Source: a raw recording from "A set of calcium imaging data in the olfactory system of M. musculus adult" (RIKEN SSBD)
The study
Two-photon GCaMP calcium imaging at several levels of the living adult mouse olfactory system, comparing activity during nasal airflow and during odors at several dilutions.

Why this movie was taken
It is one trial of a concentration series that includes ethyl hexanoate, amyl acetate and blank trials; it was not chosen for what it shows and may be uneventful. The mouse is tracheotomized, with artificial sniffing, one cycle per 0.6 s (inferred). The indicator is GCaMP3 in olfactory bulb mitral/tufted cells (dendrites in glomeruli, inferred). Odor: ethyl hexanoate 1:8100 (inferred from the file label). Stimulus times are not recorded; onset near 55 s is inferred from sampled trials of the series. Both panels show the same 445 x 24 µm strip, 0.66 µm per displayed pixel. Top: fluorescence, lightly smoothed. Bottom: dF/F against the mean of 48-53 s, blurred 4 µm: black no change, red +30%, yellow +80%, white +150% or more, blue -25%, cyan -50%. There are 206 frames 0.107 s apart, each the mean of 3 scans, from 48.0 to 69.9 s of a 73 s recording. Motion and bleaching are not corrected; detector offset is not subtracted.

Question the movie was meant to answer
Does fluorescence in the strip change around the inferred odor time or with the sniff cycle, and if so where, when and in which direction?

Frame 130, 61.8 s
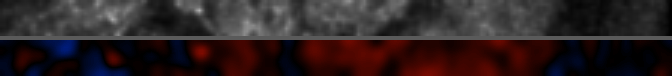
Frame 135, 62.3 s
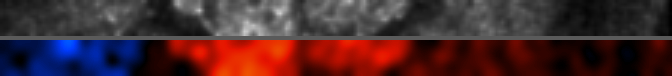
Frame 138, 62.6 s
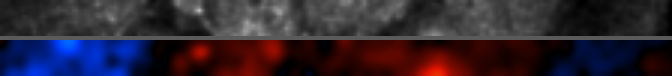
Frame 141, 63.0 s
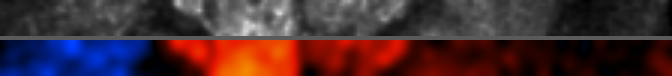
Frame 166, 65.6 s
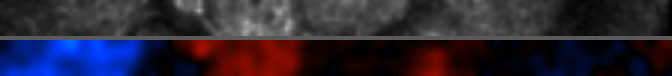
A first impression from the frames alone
The strongly excited end glomerulus sinks below baseline and keeps deepening for eight seconds instead of recovering. Seen: calcium goes from nearly +100% at 55.7 s to about -10% at 62.3 s, -15% at 62.6 s, -14 to -18% at 65.6 s and about -20% at 69.9 s, sharply bounded at the glomerular edge, with its rhythm cut to about 1%. Inference: after-hyperpolarization or receptor adaptation would be expected to be deepest early and then relax. Slow deepening suggests growing inhibition, loss of tonic airflow drive, slow indicator or calcium-pump effects, or local focus drift. A 20% fall also implies appreciable resting calcium before odor, and an unsubtracted positive detector offset would make the true fractional fall larger. The absence of a comparable dip in the blank (notes) argues against bleaching alone.

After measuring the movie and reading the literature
One excited glomerulus falls silent after its odor
In one mouse, a single smell-processing unit excited by ethyl hexanoate dropped below its starting calcium level and largely lost its sniff rhythm for the remaining eight seconds of both ethyl hexanoate recordings, while its equally excited neighbours did not; the continued sinking in this recording did not repeat and may be baseline drift.

What went against the finding comes first. The progressive deepening occurs in 1 of 2 ethyl hexanoate trials. In this trial its slope, -0.89 %/s, matches a decline present before odor, -0.85 %/s; at 1:900 the dip is flat, +0.16 %/s. Nor is the dip a general consequence of excitation: 2 of 11 strong responses in five movies show it, both in the same glomerulus. And in the blank that glomerulus sank to -10% during the valve window without having been excited.

What remains is clear in the pixels. When ethyl hexanoate ends, the end glomerulus goes from about +44% to -12.5% within a second or so, and to -20% by 70 s. Every one of 24 tiles is below baseline, the change ends at the border, and the sniff-locked oscillation falls from 5.3 to 1.1%. At the stronger dose it again falls to -16% and the oscillation to 0.7-1.6%. After blank and both amyl acetate trials the late level is -1.8 to -3.6% with an oscillation of 5.6-5.7%.

Averaging, blurring or excerpting did not make it: a border-free core of the gray panel shows it too. The baseline window adds a few percent in this trial. The excerpt does hide whether it recovers before 73 s. Lateral movement is under 0.2 px. G5, with a larger calcium load after amyl acetate, returns to baseline, against activity-dependent bleaching. Rhythm and relative brightness are normal in the present trial although the 1:900 trial came two files earlier, so the earlier dip was not permanent. The highly active G2 in amyl acetate leaves this glomerulus unaffected, against lateral inhibition from G2.

The mechanism is untested. I infer that this glomerulus rests on tonic and sniff-driven input, and that its sensory neurons or their terminals are left adapted by strong odor. Basal, partly airflow-driven glomerular activity is established (PMC13116878). Intraglomerular inhibition or after-hyperpolarization is the main rival. G2, equally excited, shows elevated calcium and stronger rhythm afterwards, so receptor or circuit type must matter, and one glomerulus in one mouse cannot say which.

The nearest paper opened, PMC8059884, shows mitral/tufted calcium suppression accompanied by reduced glutamate, scored to 0.5 s after odor. What is left as new is the duration and loss of rhythm in a single glomerulus: a new case of a known kind. The probable source paper was not readable, so it may already plot this. The deciding test is sensory-terminal imaging through odor offset until recovery.

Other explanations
1. Intraglomerular inhibition or intrinsic after-hyperpolarization of mitral/tufted cells: for - follows excitation, confined to the glomerulus; against - no relaxation in 8 s at 1:900, and 9 of 11 other strong responses lack it. About 28%; untested.
2. Lateral inhibition from neighbours active after offset: against - G2 is higher after amyl acetate (35-54% late) with the end glomerulus at -1.8 and -3.1% and its rhythm intact; the spot differs between doses (+44% and +13% at 63-64.5 s) with the same dip. Neurons outside the strip are unseen. About 8%.
3. Bleaching, also activity-dependent: against - G5 in amyl acetate had larger integrated signal (5.8 and 4.3 against 3.9 dF/F.s) and ends near 0; rhythm and relative brightness normal in trial 22. Under 2%.
4. Focus or lateral drift: against - shift under 0.2 px, other glomeruli unaffected, odor-dependent. No structural channel. About 2%.
5. Airflow change at valve closure: against - absent after blank and amyl acetate offsets, G2 and G3 rhythms persist. For a role of airflow - the blank fall during the valve window. About 4% as the whole cause.
6. Indicator or calcium-pump undershoot: for - prior calcium load; against - none in G5 or G2 with equal or greater load. About 6%.
7. Drift, for the deepening only: for - equal slope before odor, flat at 1:900 (+0.16 %/s). Against - linear extrapolation leaves only -2 to -3.6%, too little given -16% in the drift-free 1:900 trial; and amyl acetate 1:900 drifted -1.22 %/s before odor yet ended near -3.7%. So drift need not continue linearly, and true slow deepening is not excluded.

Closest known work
Nearest opened: PMC8059884, glutamate and calcium imaging on mitral/tufted dendrites. Same: calcium below baseline, nearly always with glutamate below baseline, OSN adaptation named as a possible cause. Differs: suppression scored from odor onset to 0.5 s after offset. Left as new: an at least 8-s post-odor low state with lost sniff rhythm, in one glomerulus.
PMC13116878 (opened): stable basal glomerular activity partly from endogenous and airflow-evoked OSN spiking. Same: room to fall below rest. Differs: no post-odor silence on this scale in the passages read.
PMC8474650 (opened): mitral/tufted adaptation in the bulb to odor repeated at 6 s. Differs: response size; favours a bulbar share.
PMC5719977 (opened): mitral cells adapt during 40-s odors. Differs: during odor.
PMC7986538 (opened): OSN spontaneous firing depends on constitutive receptor activity. Background only.
PMC11908152 (opened): excitation and suppression across concentrations in mitral/tufted glomeruli. Differs: not post-odor silence.
PMC3610170 and PMC4672005 (opened): nothing on a post-odor sub-baseline phase in the passages read.
PMC3761593, Patterson et al. 2013, odor afterimage: seen only in a reference list, not readable; a lead, possibly closer.

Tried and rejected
Processing: averaging 3 scans (0.107 s) and the 4 um blur cannot create an 8-s, odor-specific, glomerulus-shaped fall; a border-free core of the unblurred-by-4-um gray panel shows it in both trials (-33.8 and -28.3%, rhythm 9.0 to 2.0 and 10.0 to 2.5). Choice of the 48-53 s baseline enlarges the dip here (-19.0 against -15.8% at 67-70 s) but not at 1:900 (-16.0 against -15.7%). The excerpt ends at 69.9 s of 73 s and so hides any recovery; single optical plane, no projection. Bleaching, drift and lateral inhibition: see rivals. Pre-odor line subtraction: over-extrapolates. Dose dependence of depth: not claimed. Not run because impossible here: terminal imaging, receptor block, structural reference, last 3 s and the next trial.

